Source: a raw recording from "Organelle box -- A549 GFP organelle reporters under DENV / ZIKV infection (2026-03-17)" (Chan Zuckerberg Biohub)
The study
Live A549 human lung adenocarcinoma cells, each well carrying one GFP-tagged organelle marker, were imaged in 3D every 6 hours on an Andor Dragonfly spinning-disk confocal under four conditions: two uninfected replicate wells, Dengue virus and Zika virus.

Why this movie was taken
It is one field of an uninfected control well (B1), one of 18 control fields with this marker, collected for comparison with 9 Dengue and 8 Zika fields. Left: GFP-tagged NPM1, a nucleolus marker, as a maximum projection that may not span the cells' whole depth, shown with gamma 0.7; the brightest parts can saturate. Right: one plane of label-free phase, reconstructed from brightfield. There are five frames, at 0, 6, 12, 18 and 24 h after the first; 0.353 µm per pixel. Cells can move, divide or detach unseen between frames. Bleaching, drift and focus are not corrected. Machine-predicted nucleus and membrane channels are not shown. Fields of one well may overlap and are not independent replicates.

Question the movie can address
In cells given no virus, what do the NPM1 signal, its distribution within cells, and the cells' number and shape do over 24 h, as a baseline for the infected wells?

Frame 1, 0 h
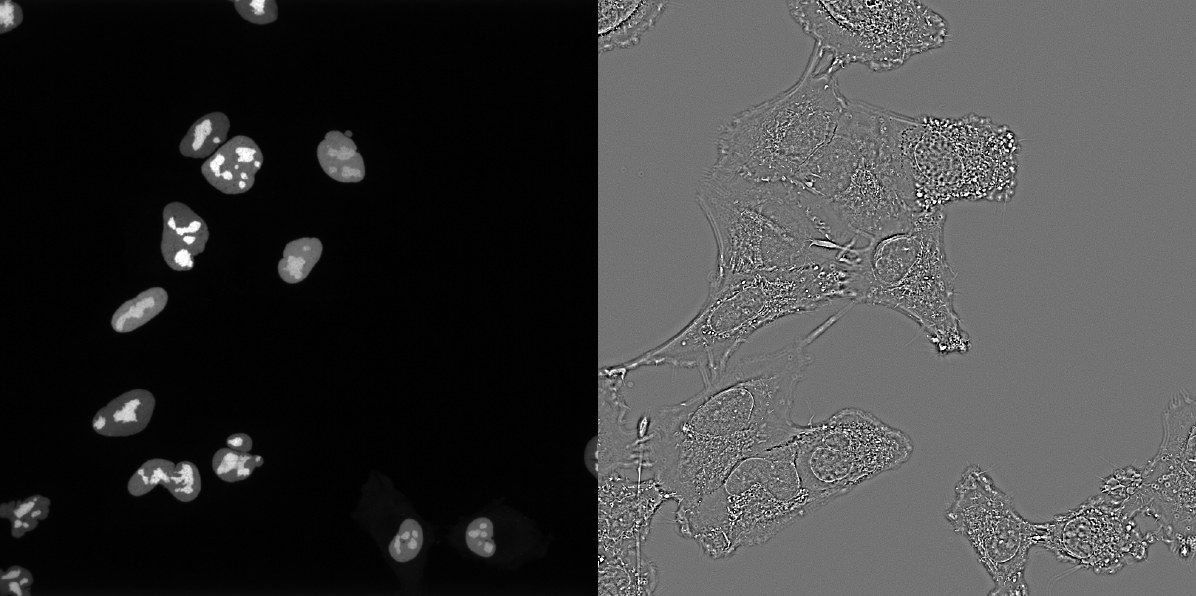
These A549 cells are making ribosomes, and GFP-tagged NPM1 marks where. NPM1 is an abundant pentamer-forming protein that concentrates in the nucleolus's outer granular component, where it binds rRNA and ribosomal proteins and helps pre-ribosomal subunits mature. It exchanges constantly with the nucleoplasm. In other work, blocking rRNA synthesis rounds nucleoli and releases NPM1 into the nucleoplasm (dispersal by actinomycin D: PMC5133708), and mitosis disperses it through the cell. This uninfected well shows how much these features vary without virus, the baseline for Dengue and Zika.

At this point NPM1 is most concentrated in nucleoli in every cell, with a weaker nucleoplasmic pool and almost none in the cytoplasm. The cells fall into two distinct states. In just over half of the complete nuclei the nucleoli are four to six times brighter than the nucleoplasm, and many are large, lobed and irregular, consistent with active ribosome production, though shape alone does not measure it. In the rest the ratio is only about two, because the nucleoplasm holds more NPM1 and the nucleoli less; these nuclei are not simply dimmer overall. Two neighbouring cells of this second kind have small nuclei, rounded nucleoli and faint cytoplasmic signal; they may be recently divided sisters. Several nuclei are indented or lobed, and one lies beside a small nuclear body with its own NPM1 focus, probably a sign of this cancer line's unstable genome. The cells are spread and touching in loose groups, with bare substrate left to colonise and no clear mitotic cell.

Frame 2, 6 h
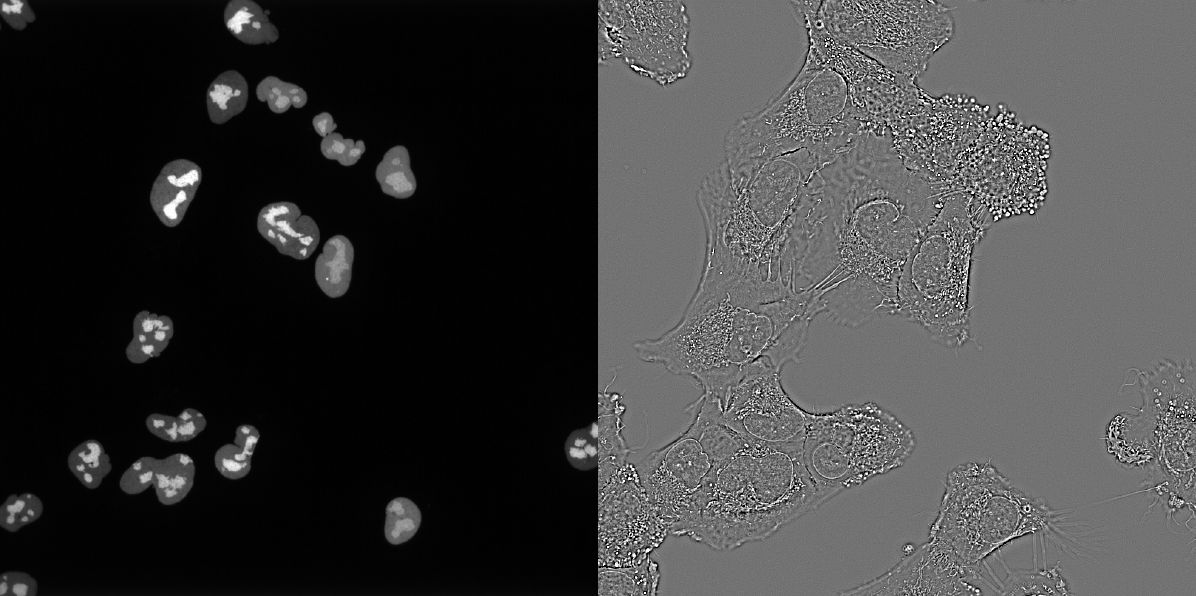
The uninfected cells are still moving and probably dividing, while NPM1 stays nucleolar. In the lower cluster, two smaller nuclei with several separate nucleoli now flank the position of one larger nucleus. They are matched in size (about 155 to 160 µm² each, against about 240 µm² before) and in NPM1 contrast, so they are probably daughters of a division completed between frames, although migration could also explain them. After mitosis, daughters are known to rebuild nucleoli as rRNA synthesis restarts, and small ones often fuse.

Among the granular cells at the group's upper edge, more nuclei of the low-contrast kind are visible, with raised nucleoplasmic NPM1 and paler nucleoli; two are strongly lobed, one beside a small separate NPM1-containing body. Division, entry from outside and uneven chromosome segregation are all possible.

Of the suspected sister pair, one nucleus remains nearby, larger and without visible cytoplasmic NPM1. If it is the same cell, this fits completed nuclear import after division. The earlier "small nuclear body" now appears continuous with a dumbbell-shaped nucleus, so it may have been a lobe. Strong and weak nucleolar contrast still coexist as two separate groups, with no population-wide NPM1 release.

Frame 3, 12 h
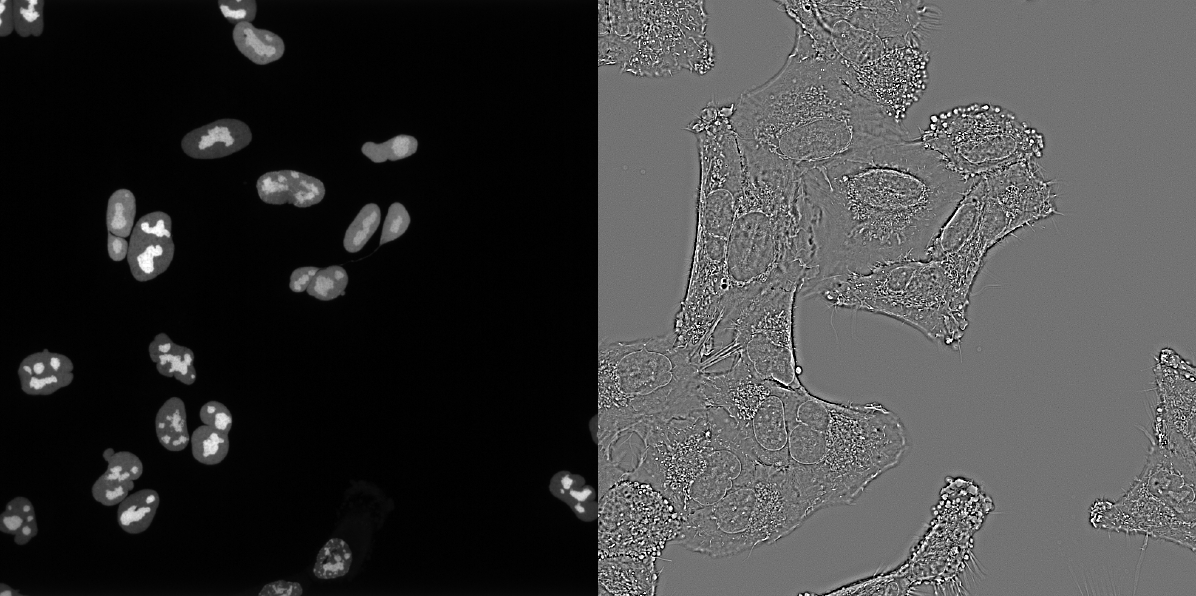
The cells are still dividing, and one division seems to have separated its chromosomes incompletely. Near the right side of the upper group, a teardrop-shaped nucleus tapers into a thin NPM1-containing thread running toward a two-lobed neighbour that also carries a tiny bud. This fits a chromatin bridge, in which DNA stays stretched between daughters after their nuclei and nucleoli have re-formed. The division itself was not seen. Such bridges form spontaneously in cancer lines, so virus is not needed to explain abnormal nuclei here.

At the lower edge, two adjacent nuclei, one cut by the field border, both hold many small NPM1 foci among larger ones, and the fully visible cell also has faint cytoplasmic NPM1. The matched pair is most simply read as sisters in early G1, reimporting NPM1 and rebuilding nucleoli together; stress would be less likely to pick out just these two neighbours.

A narrow cell of the low-contrast kind, with a smaller satellite nucleus, now lies beside the brightest upper nucleus, probably after migrating there. More nuclei are in the field, but cells also entered at its edges, so this does not measure proliferation. NPM1 remains mainly nucleolar, with contrast still differing between cells.

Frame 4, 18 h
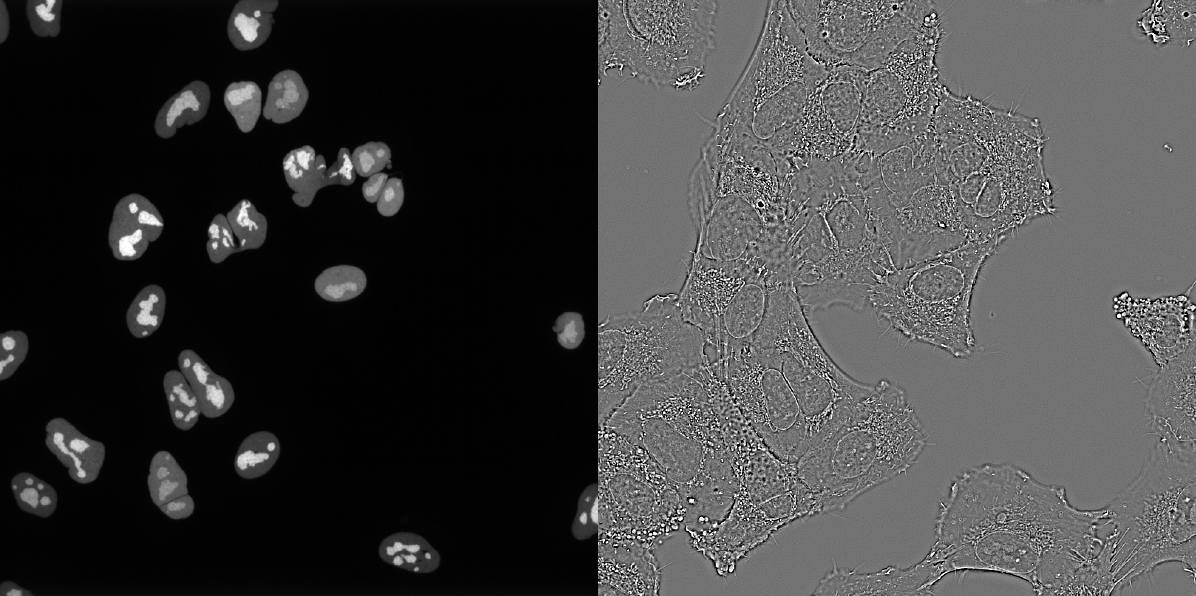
The cells keep their NPM1 in nucleoli while moving, spreading and reshaping their nuclei. At the bottom edge, one of the suspected early-G1 sisters, if it is the same cell, is now broad and flat, with a larger nucleus (about 180 µm², from about 120), fewer, larger, smoother nucleoli and no visible cytoplasmic NPM1. That fits completed import and nucleolar fusion, and weakens the stress explanation.

In the upper group, two brightly labelled sets of nuclear lobes are each joined by an NPM1-containing strand. Probably these are incompletely separated daughters or lobed nuclei in single cells; their ancestry is uncertain because cells were rearranged. Beside one of them, three low-contrast nuclei lie close together. A fine NPM1-containing thread still arches between two of them and the third carries a small bud, so this is probably the bridged set of 6 h earlier, drawn together with its bridge unbroken. In other human cells too, chromosome bridges may stay unbroken into interphase (PMC8505897).

In the lower cluster, the dumbbell nucleus and its neighbour probably stayed together. The dumbbell's constriction has relaxed, suggesting that some lobing is reversible deformation rather than division. Weak and strong nucleolar contrast still coexist, without general NPM1 release.

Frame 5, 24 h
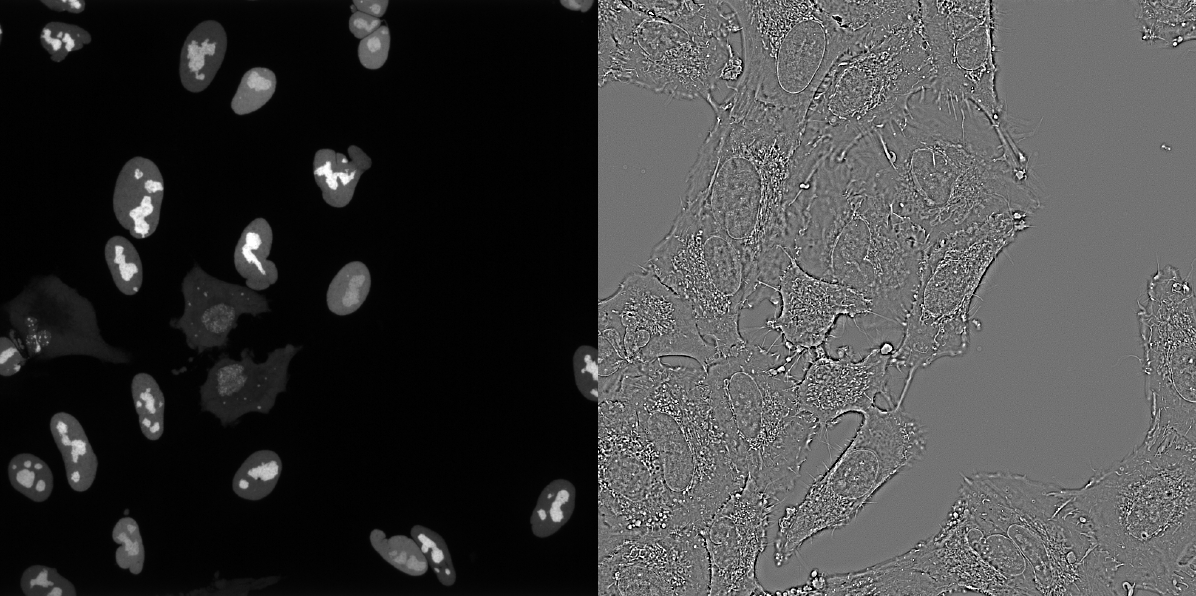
Two neighbouring cells have almost certainly just divided and are rebuilding their nucleoli. NPM1 fills their cytoplasm, at roughly a third to two fifths of the nuclear level, while their small nuclei hold many fine foci instead of large nucleoli. Scattered cytoplasmic dots resemble nucleolus-derived foci, which are known to keep NPM1 into G1 while prenucleolar bodies form inside the nuclei (PMC3347620). Their nearly equal total NPM1, compact granular bodies and the gaps around them favour sisters still respreading over stress. The mother was probably the formerly dumbbell-shaped nucleus nearby, now missing from its place beside a persisting neighbour.

A cell at the left edge also has NPM1 through its cytoplasm, but it is broad, flat and unpaired, and its nucleus is in several small pieces with bright foci. It may have left mitosis abnormally, or its squeezed nucleus may have ruptured and leaked; ordinary early G1 is less likely. Another cell's process at the lower edge contains faint NPM1, but its nucleus is outside the field.

In the upper group, both strand-joined sets of lobes now appear to be single notched or lobed nuclei, which favours flexible lobed nuclei if they are the same cells. The finer thread persists: three low-contrast nuclei at the top edge match the earlier trio, and two are still joined.

Elsewhere NPM1 remains nucleolar. For the infected wells, cytoplasmic NPM1 in paired cells is therefore expected from division alone, and an occasional unpaired cell can show it without virus.

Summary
Ribosome production holds NPM1 in the nucleolus, where it binds rRNA and assembling subunits while exchanging with the nucleoplasm. In these uninfected cells that arrangement persisted from 0 to 24 h: nearly every interphase nucleus kept nucleolar NPM1 and a weaker nucleoplasmic pool. The nuclei formed two lasting groups, one with nucleoli about four to eight times brighter than the nucleoplasm and a smaller one with a ratio near two. Nucleoli varied from lobed masses to several round bodies.

Most exceptions looked postmitotic. A suspected sister pair had faint cytoplasmic NPM1 at 0 h. Two adjacent nuclei with many small foci at 12 h were probably early G1 sisters; one was probably the cell that had fewer, larger nucleoli and no visible cytoplasmic signal at 18 h. At 24 h, two neighbours had NPM1 throughout the cytoplasm and fine nuclear foci, almost certainly early G1 sisters reimporting NPM1. A broad, unpaired cell with a fragmented nucleus also had cytoplasmic NPM1 then, probably from abnormal mitotic exit or nuclear rupture. No mitosis was caught.

Cells meanwhile moved, changed neighbours and covered more substrate. Many nuclei were lobed, and a thin thread joining two low-contrast nuclei at 12 h was probably the one still visible at 18 and 24 h.

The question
The movie answers the question partly. All five frames show that NPM1 stays mainly nucleolar without virus, with no population-wide release; 0, 12 and 24 h show occasional cytoplasmic signal, mostly in pairs. Two other uninfected fields also show such pairs, both contrast groups and occasional unpaired cells with dispersed NPM1. Visible nuclei rise from 16 or 17 to about 27, but entry at the edges and ambiguous lobes prevent a division rate. Cells remain mostly spread and go from covering about 45% to about 70% of the field, alternating between broad, elongated and compact shapes, without widespread rounding or loss. Saturation touches only small parts of the brightest nucleoli. Mean NPM1 signal in high-contrast nuclei falls by roughly 15% over 24 h, which bleaching, focus or cell turnover could explain. One field cannot define the control range or show a viral effect.

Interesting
First, the 24 h pair suggests that cytoplasmic NPM1 outlasts nuclear re-formation and the start of respreading. I am fairly sure these are early G1 sisters, but unsure how long recovery takes. Imaging every few minutes with a chromatin label, with and without an RNA polymerase I inhibitor, would time import and test whether rRNA synthesis drives nucleolar rebuilding.

Second, two kinds of nuclear link behave differently. The broad strands between bright lobes at 18 h are gone at 24 h, as expected of soft nuclei deformed by crowding and migration. The fine thread probably lasts from 12 to 24 h, as expected of an unbroken chromatin bridge from missegregation. The shapes are clear; their cause is not. DNA, lamin and cGAS labelling with lineage tracking would separate bridges and micronuclei from reversible lobes.

Third, nuclei with weak nucleolar contrast recur, often near one another in the upper group. Their mean NPM1 signal matches the others', but their nucleoplasm holds about one and a half times as much. That argues against simply lower tag expression and for different partitioning. The suspected 0 h sisters share the state, so it may be inherited or set by cell-cycle stage; this is a guess. Tracking lineages, then measuring nascent rRNA and NPM1 phosphorylation in the same cells, would distinguish these possibilities.

